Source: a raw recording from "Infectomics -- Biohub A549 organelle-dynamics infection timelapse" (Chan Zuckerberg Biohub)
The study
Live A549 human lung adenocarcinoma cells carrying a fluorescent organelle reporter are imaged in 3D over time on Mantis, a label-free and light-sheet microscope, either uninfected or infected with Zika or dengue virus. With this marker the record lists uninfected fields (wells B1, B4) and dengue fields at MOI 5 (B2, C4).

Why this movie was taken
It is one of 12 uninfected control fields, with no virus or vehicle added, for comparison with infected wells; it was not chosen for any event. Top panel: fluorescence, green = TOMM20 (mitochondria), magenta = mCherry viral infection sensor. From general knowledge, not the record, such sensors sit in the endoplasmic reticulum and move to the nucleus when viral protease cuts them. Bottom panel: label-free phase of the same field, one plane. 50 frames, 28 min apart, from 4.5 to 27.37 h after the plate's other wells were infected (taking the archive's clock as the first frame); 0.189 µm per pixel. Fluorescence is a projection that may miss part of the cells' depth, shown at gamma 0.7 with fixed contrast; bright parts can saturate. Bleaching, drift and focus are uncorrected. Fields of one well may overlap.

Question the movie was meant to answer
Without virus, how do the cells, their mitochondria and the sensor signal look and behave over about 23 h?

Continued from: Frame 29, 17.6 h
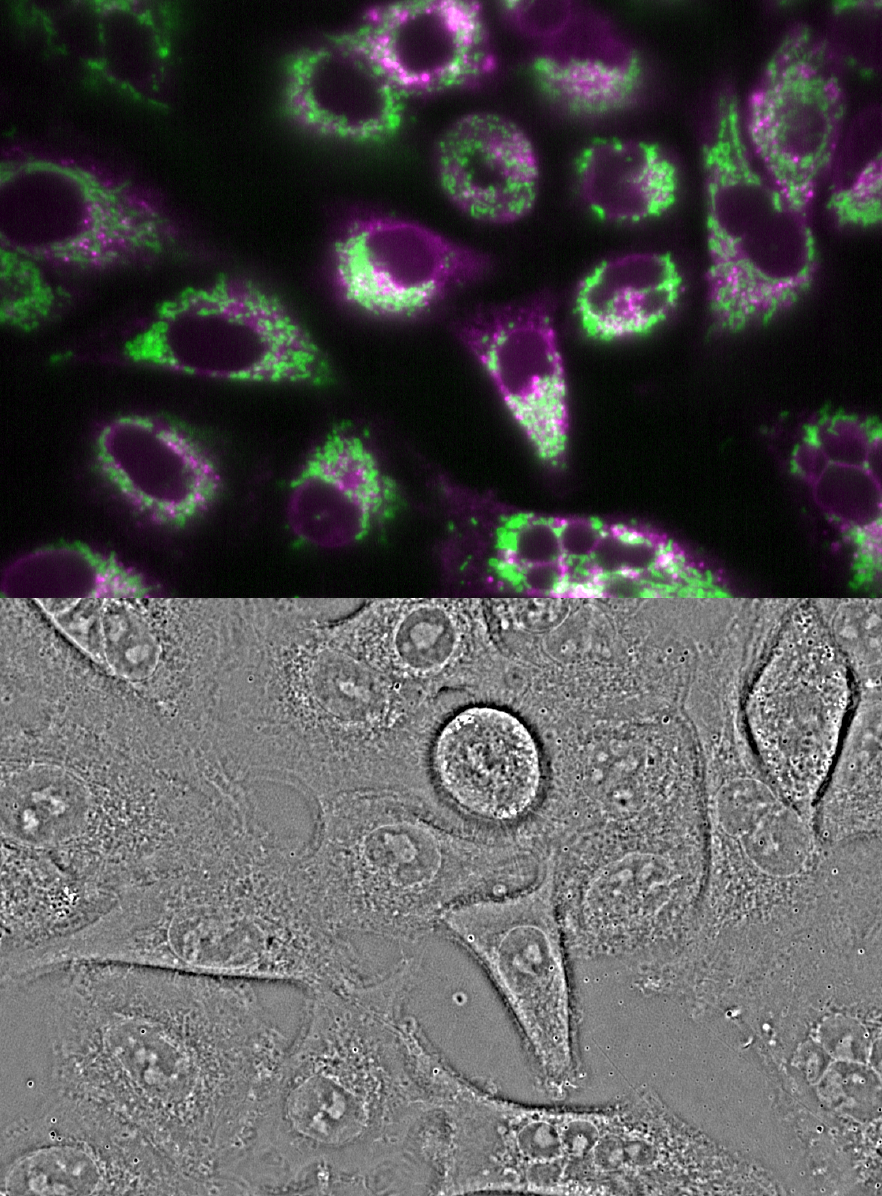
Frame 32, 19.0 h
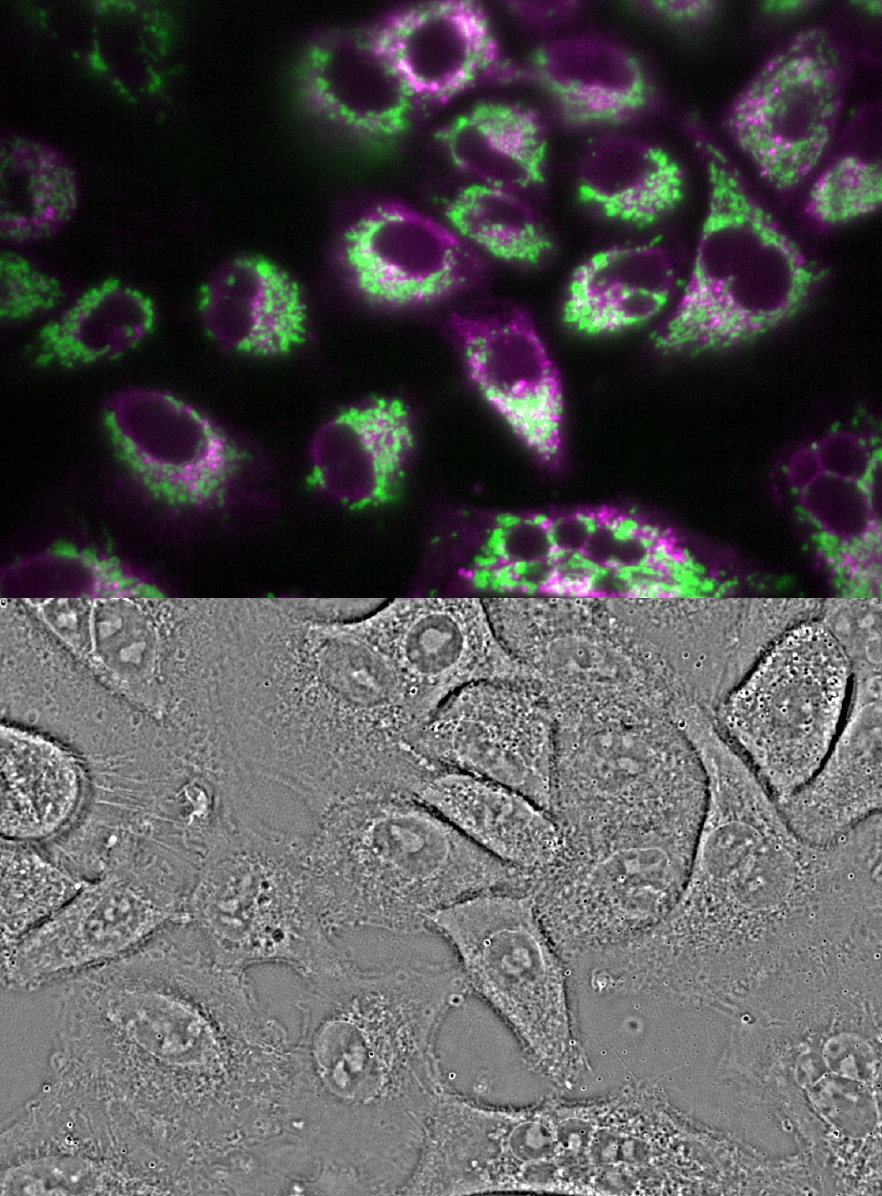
Two cells complete division and a third enters it, so the population keeps cycling without virus. The upper-island sphere has cleaved by 18.0 h into two touching spheres of unequal apparent size. Their nuclei are clear by 18.5 h, and by 19.0 h both are spreading as wedges against each other, with mitochondria returning to short tubules.

The elongated lower-island cell is spread with an intact nucleus at 17.6 h. By 18.0 h it has contracted into a lens still tethered at its tips, with mitochondria broken into scattered grains around a dark central bar, probably the metaphase plate. Daughters joined by a bridge lie along the long axis at 18.5 h, perhaps because those anchors oriented the spindle. By 19.0 h both nuclei have re-formed, and one daughter's mitochondria cap the side away from its sister.

A neighbouring flat cell, its nucleus intact at 18.5 h, is now a rounded mitotic cell with retraction fibres and granular mitochondria. Nuclear sensor haze shows no clear rise, in new daughters or in interphase cells.

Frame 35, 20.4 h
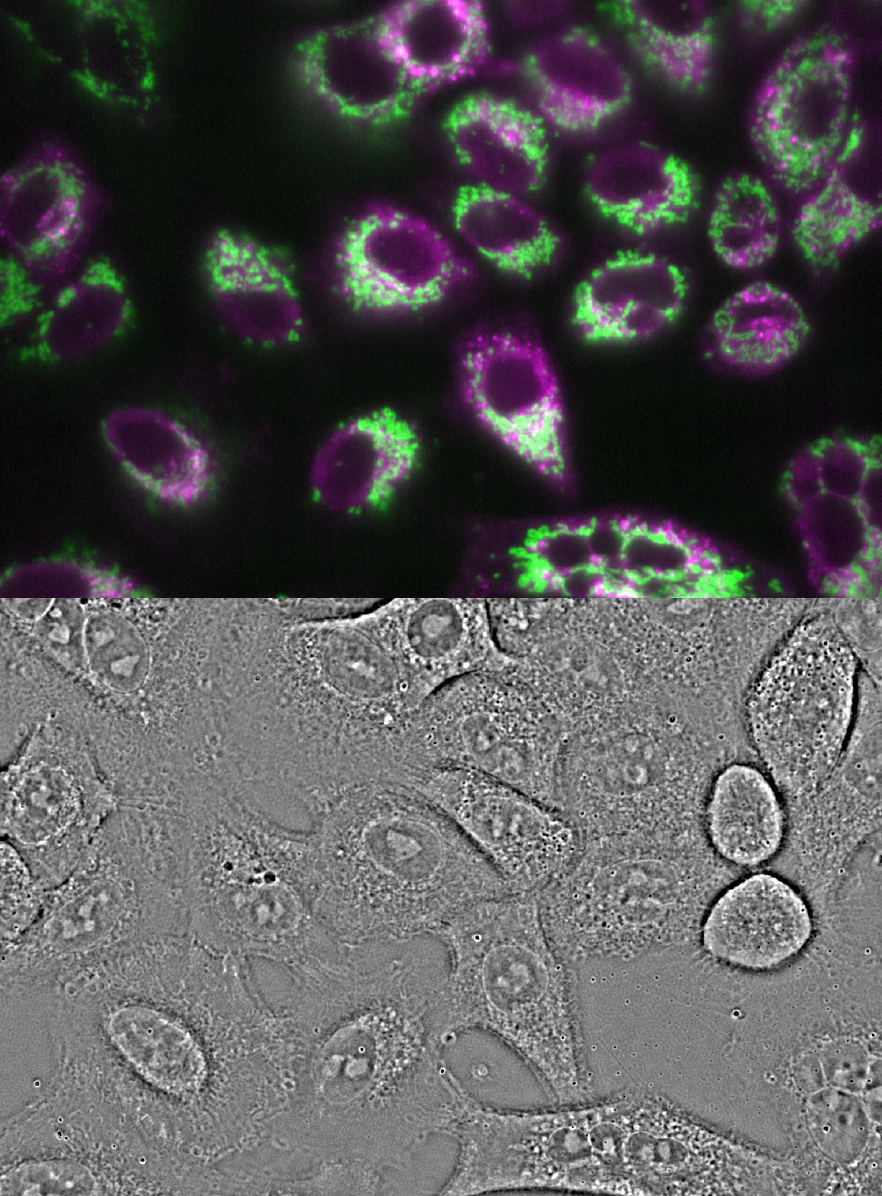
Another division runs to cleavage without virus, and the tethered shape again appears to set its axis. The large pointed cell at the upper island's free side is spread with an indented nucleus at 19.4 h. By 19.9 h it is a teardrop, still anchored by its tail and by retraction fibres, with granular mitochondria around a dark core, probably chromosomes. By 20.4 h two touching spheres of unequal apparent size lie along the former tail axis, each with mitochondria and sensor-marked membrane; anchorage probably helped orient the spindle.

The mitotic cell at the field edge becomes a smaller, ruffled cell at 19.4 h, then spreads around a re-formed nucleus, its sister probably out of view. The two upper-island daughters flatten, regain nucleoli and collect mitochondria into peripheral caps.

In the broad lower-island cell, mitochondria draw in against a sharper-edged nucleus, perhaps an early contraction before mitosis. Its nuclear sensor haze does not change, and other nuclei show no clear rise.

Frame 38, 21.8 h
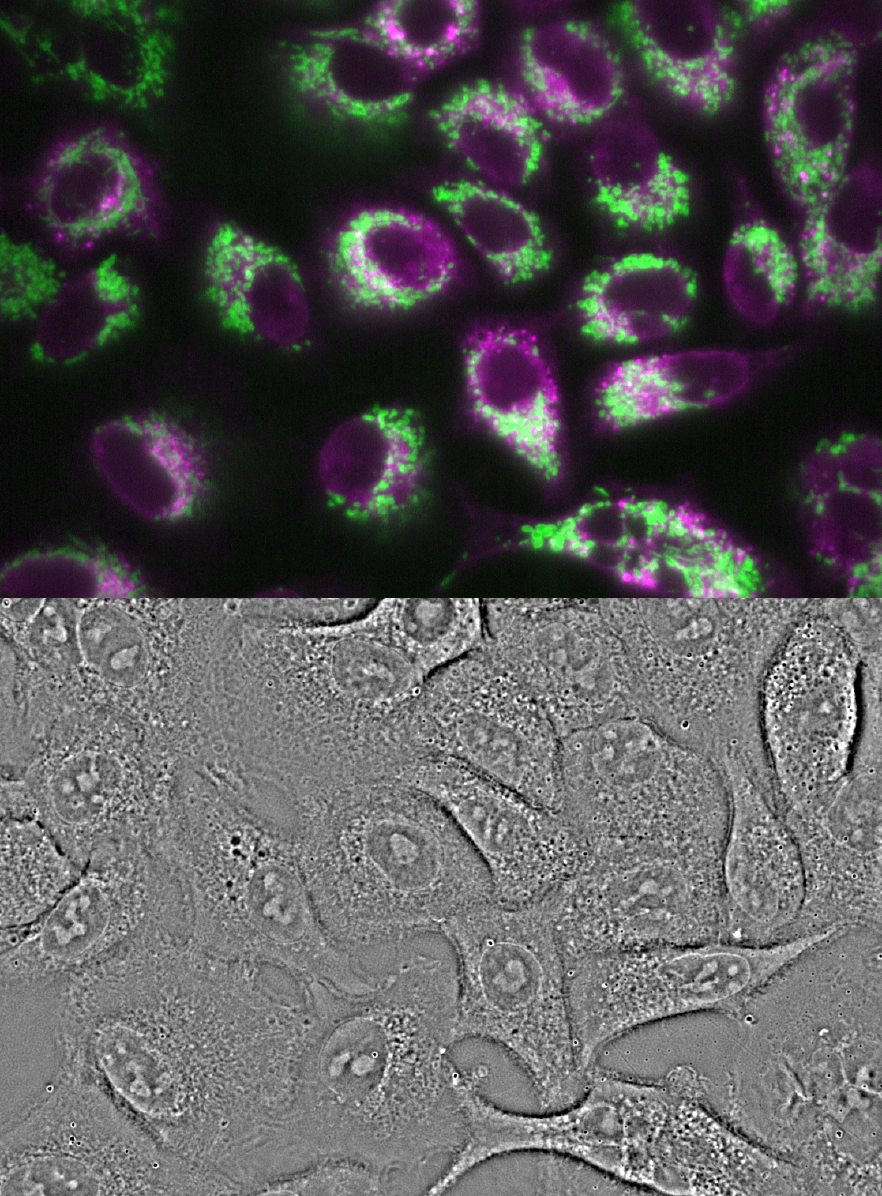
The two newest daughters leave mitosis quickly and regain polarity, this time across the axis on which they divided. By 20.8 h both spheres have spread and their nuclei have re-formed. The lower one is already a spindle lying almost at right angles to the line between the sisters, its nucleus toward one end and its mitochondria massed at the other. By 21.8 h it reaches two neighbours, closing off a cell-free gap, so adhesion to its surroundings probably now shapes it. Its sister turns more slowly: mitochondria that ringed its nucleus collect into a one-sided cap. A bright spot still lies between them, probably the midbody, so abscission looks unfinished.

The broad lower-island cell keeps its nucleus and nucleoli, so my suggestion of early mitosis is not supported. The large multinucleated cell narrows into a long process, its nuclei still separate. Several cells' mitochondria look like rounded rings, the outline TOMM20 gives to a thick or end-on outer membrane. Such rings were present hours earlier, in the multinucleated cell by 18 h, and are no commoner now, so fresh swelling is not indicated. Nuclear sensor haze does not clearly rise.

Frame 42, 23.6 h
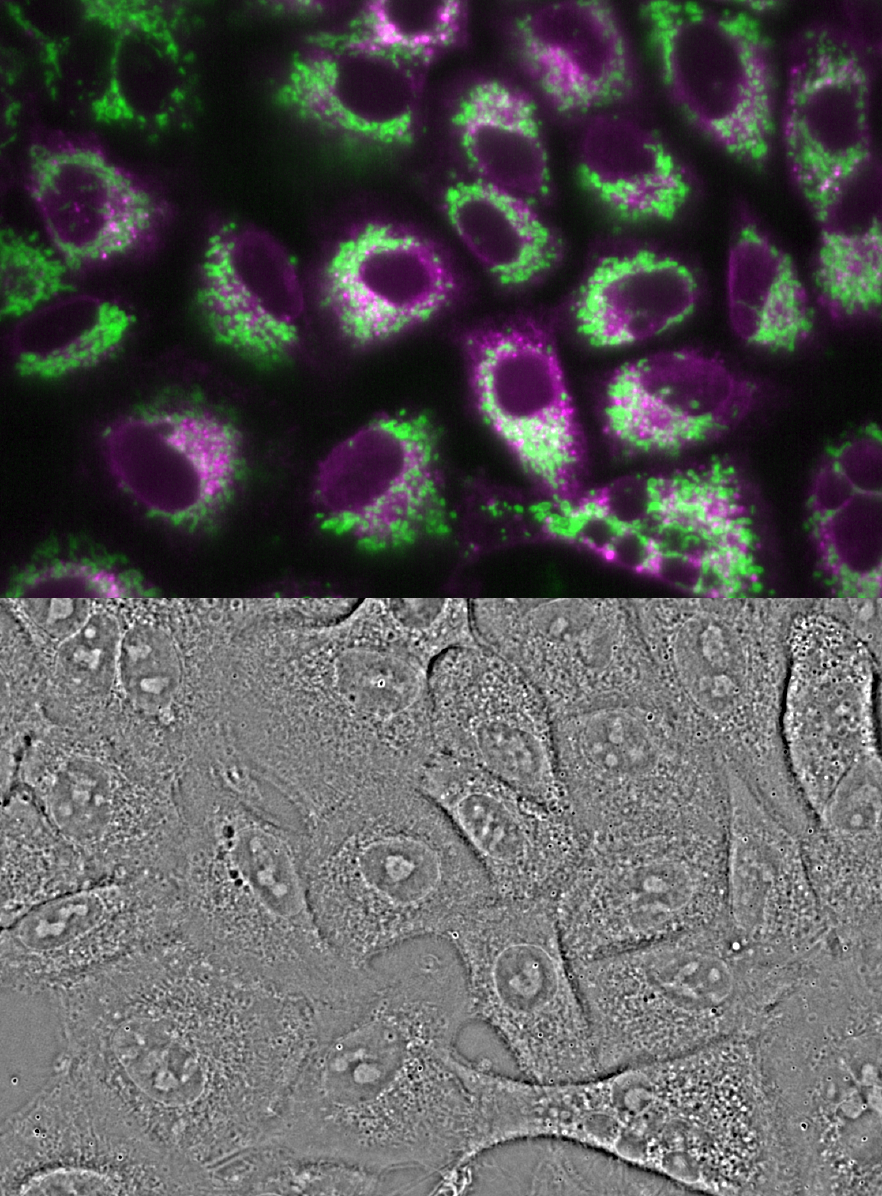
The population pauses between divisions: no cell rounds up, and spreading cells reduce the open space and fit together more like an epithelial sheet. The lower of the newest daughters withdraws its pointed process by 22.2 h, then broadens into a flat polygon against its neighbours, its mitochondria extending from one end along the nucleus. Loss of an adhesion at the tip probably let myosin retract the process, while cell–cell contact and actin spreading set the new shape. Its sister is squeezed into a narrow strip at 22.2–22.7 h, then widens into a wedge. A bright spot still lies near their border, so it could be a midbody remnant rather than proof of unfinished abscission.

The large multinucleated cell keeps its taut, concave-edged process throughout while its body broadens, meeting the polygonal daughter and closing the gap between them by 22.7 h; its nuclei stay separate. One cell thus holds tension at one end and spreads at the other. Ring-like mitochondria persist without clear cell rounding or death; nuclear sensor haze shows no sustained rise.

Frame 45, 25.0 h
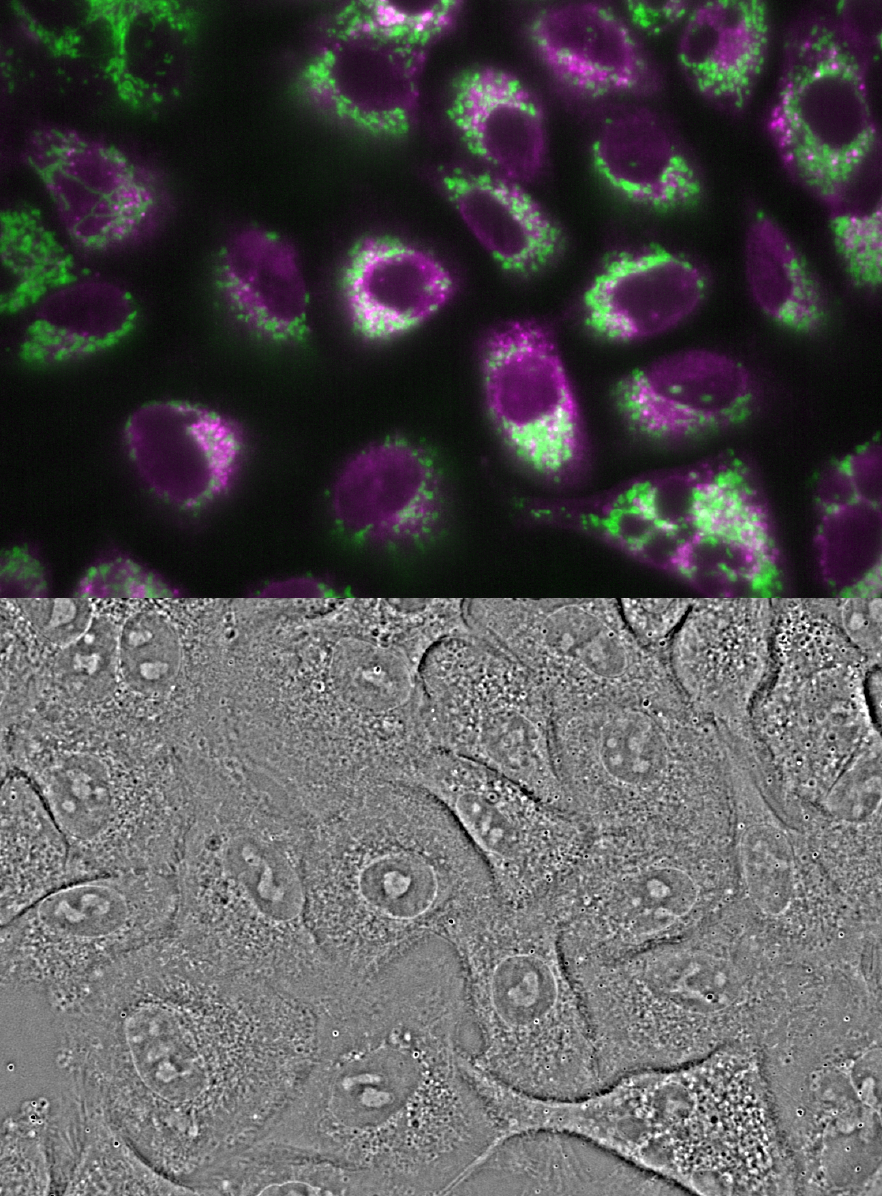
Division resumes, with two cells on opposite sides of the field passing through mitosis almost in step. Both still have a nuclear outline at 24.1 h, are spheres with granular mitochondria at 24.6 h, and have been replaced by adjacent daughters at 25.0 h, so the pause was only a brief lull in unsynchronized cycling. The upper pair lies against each other and already has angular outlines, with mitochondria in both. The lower pair, cut by the field edge, has separated further and is spreading back over the old footprint.

Ring-like mitochondria persist in interphase cells, including the multinucleated cell, whose taut process holds only a few. Many nuclei look hazier at 25.0 h, including the strongly sensor-positive cell beside it. Mitochondria in flat cells' outskirts fade at the same time, while those over some nuclei appear more clearly, so the imaged depth probably moved upward to include ER above nuclei; protease-like release is not supported.

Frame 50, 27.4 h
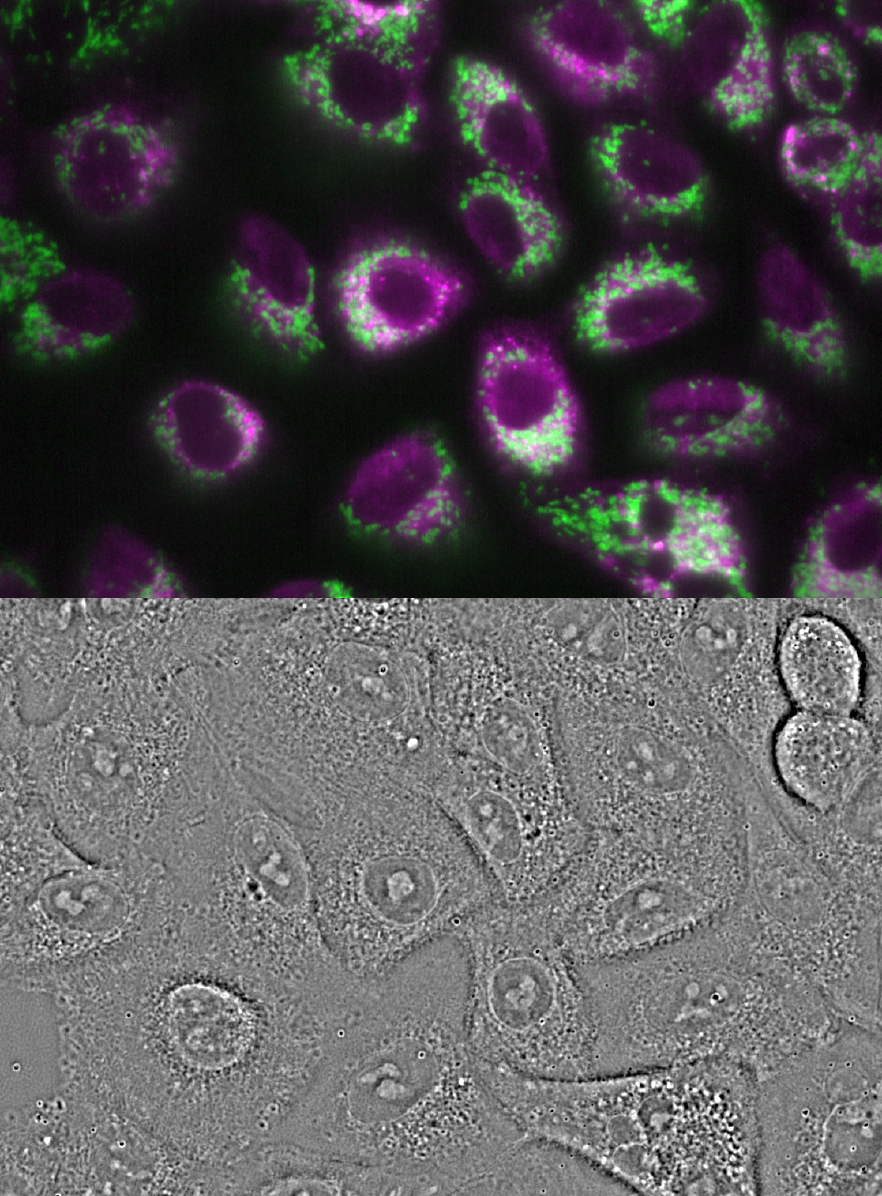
Without virus, the population is still cycling as the movie ends. The granular, sensor-speckled cell at the upper island's edge, the same cell that began the movie compact and rounded, contracts by 26.0 h and is a sphere at 26.4 h, with mitochondria in scattered grains. By 26.9 h it has cleaved into two touching daughters. At 27.4 h both remain round, with mitochondria encircling their dark centres, probably chromosomes or new nuclei, so cleavage is finished before spreading. Its long rounded spells earlier were therefore neither death nor permanent arrest.

In the broad lower-island cell, the nuclear region thickens gradually and mitochondria tighten into a ring, while the outer lamella stays flat. This could be preparation for mitosis, but the same cell gave a false alarm earlier. The multinucleated cell broadens its taut process and mitochondria extend into it, so it stays motile with its nuclei separate.

Nuclear sensor haze falls back after 25.0 h in the sensor-rich cell beside the multinucleated one and is nearly flat in some other nuclei. It climbs modestly in a few over the last hour or so, as TOMM20 also dims, so a focus shift is likelier than cleavage. The uninfected baseline is thus continued division, repeatedly reshaped mitochondria and dim nuclear signal, including a few abnormal nuclei.

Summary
Uninfected A549 cells migrate, divide and repeatedly rebuild their mitochondrial layout, while the sensor stays mostly cytoplasmic. From 4.5 to about 11 h they spread and repolarize without visible division. From 11.5–12.4 h onward, single cells enter mitosis. Most go from spread to spherical within about 28 minutes, their mitochondria shorten into scattered grains and retraction fibres mark the old footprint. Two daughters usually appear within the next hour, and as they spread their mitochondria often gather into one-sided caps. About thirteen cells divide by 27.4 h, several partly cut by the field edge, with a lull at about 21–24 h. Fission and rounding probably follow CDK1 activity, and capping probably follows microtubules refocusing at the centrosome; neither was tested here. Growth and spreading raise cell cover from roughly half the field to about nine-tenths, turning loose islands into a nearly continuous sheet. A large multinucleated cell keeps moving without dividing. The division at 12.9 h leaves one daughter with three nuclear compartments, and by about 16 h its sister's nucleus has joined them with no visible border, so that division probably failed. A cell that is compact and rounded at the start spreads, contracts again and finally divides at 26.9 h. No cell death was evident.

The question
The movie answers it partly. Without virus, cells keep dividing and fill open space (4.5 versus 27.4 h). Mitochondria alternate between perinuclear interphase networks and scattered mitotic grains (12.4 and 17.6 h). The sensor stays punctate and around nuclei, with a weak nuclear haze that differs several-fold between cells but stays nearly constant for hours within most nuclei followed. It rises in some nuclei at 25.0 h, probably through a focus change, and falls back by the next frame; a few nuclei brighten modestly over the last hour or so as TOMM20 dims. Nuclei in a dengue field of the same experiment fill with sensor several times more strongly, so none of this resembles cleavage. A bright nuclear line at 12.4 h was probably an envelope fold, since it vanished at mitosis. One field cannot give population rates, and projection, focus and bleaching prevent a firm numerical threshold for nuclear sensor.

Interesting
1. *A division that comes undone.* The daughters formed at 12.9 h were joined by a strand; by about 16 h all their nuclei sat in one cluster over one mitochondrial pool, and they stayed together where visible. Furrow regression after chromosome missegregation is likely, and in other human cells chromatin in the bridge can cause it [PMC8699595]. The result resembles the large multinucleated cell, but a shared origin is only a guess. I am confident of the clustered nuclei, moderately so of a shared cytoplasm, less so of the cause. Test with histone, lamin and plasma-membrane reporters, following the cell through its next cycle.

2. *Shape may orient division.* Three cells that stayed elongated or tethered in mitosis (13.8, 18.0 and 19.9 h) divided along that axis. Adhesions remaining through mitosis could position the spindle; in other cells, edge retraction during rounding correlates with the spindle axis [PMC4910015]. Three cases give moderate-to-low confidence. Test on micropatterns, or by cutting retraction fibres with a laser and measuring spindle angle.

3. *Ring-like mitochondria belong to the baseline.* Rounded TOMM20 outlines appear in several cells, in the multinucleated cell by 18 h, and also occur in other uninfected fields from the start. They do not become commoner late in the movie, so they need not mean stress; confidence is moderate, since focus affects whether a ring is resolved. Test with a membrane-potential dye and higher-resolution matrix imaging. It matters because dengue could be blamed for an appearance that controls already show.

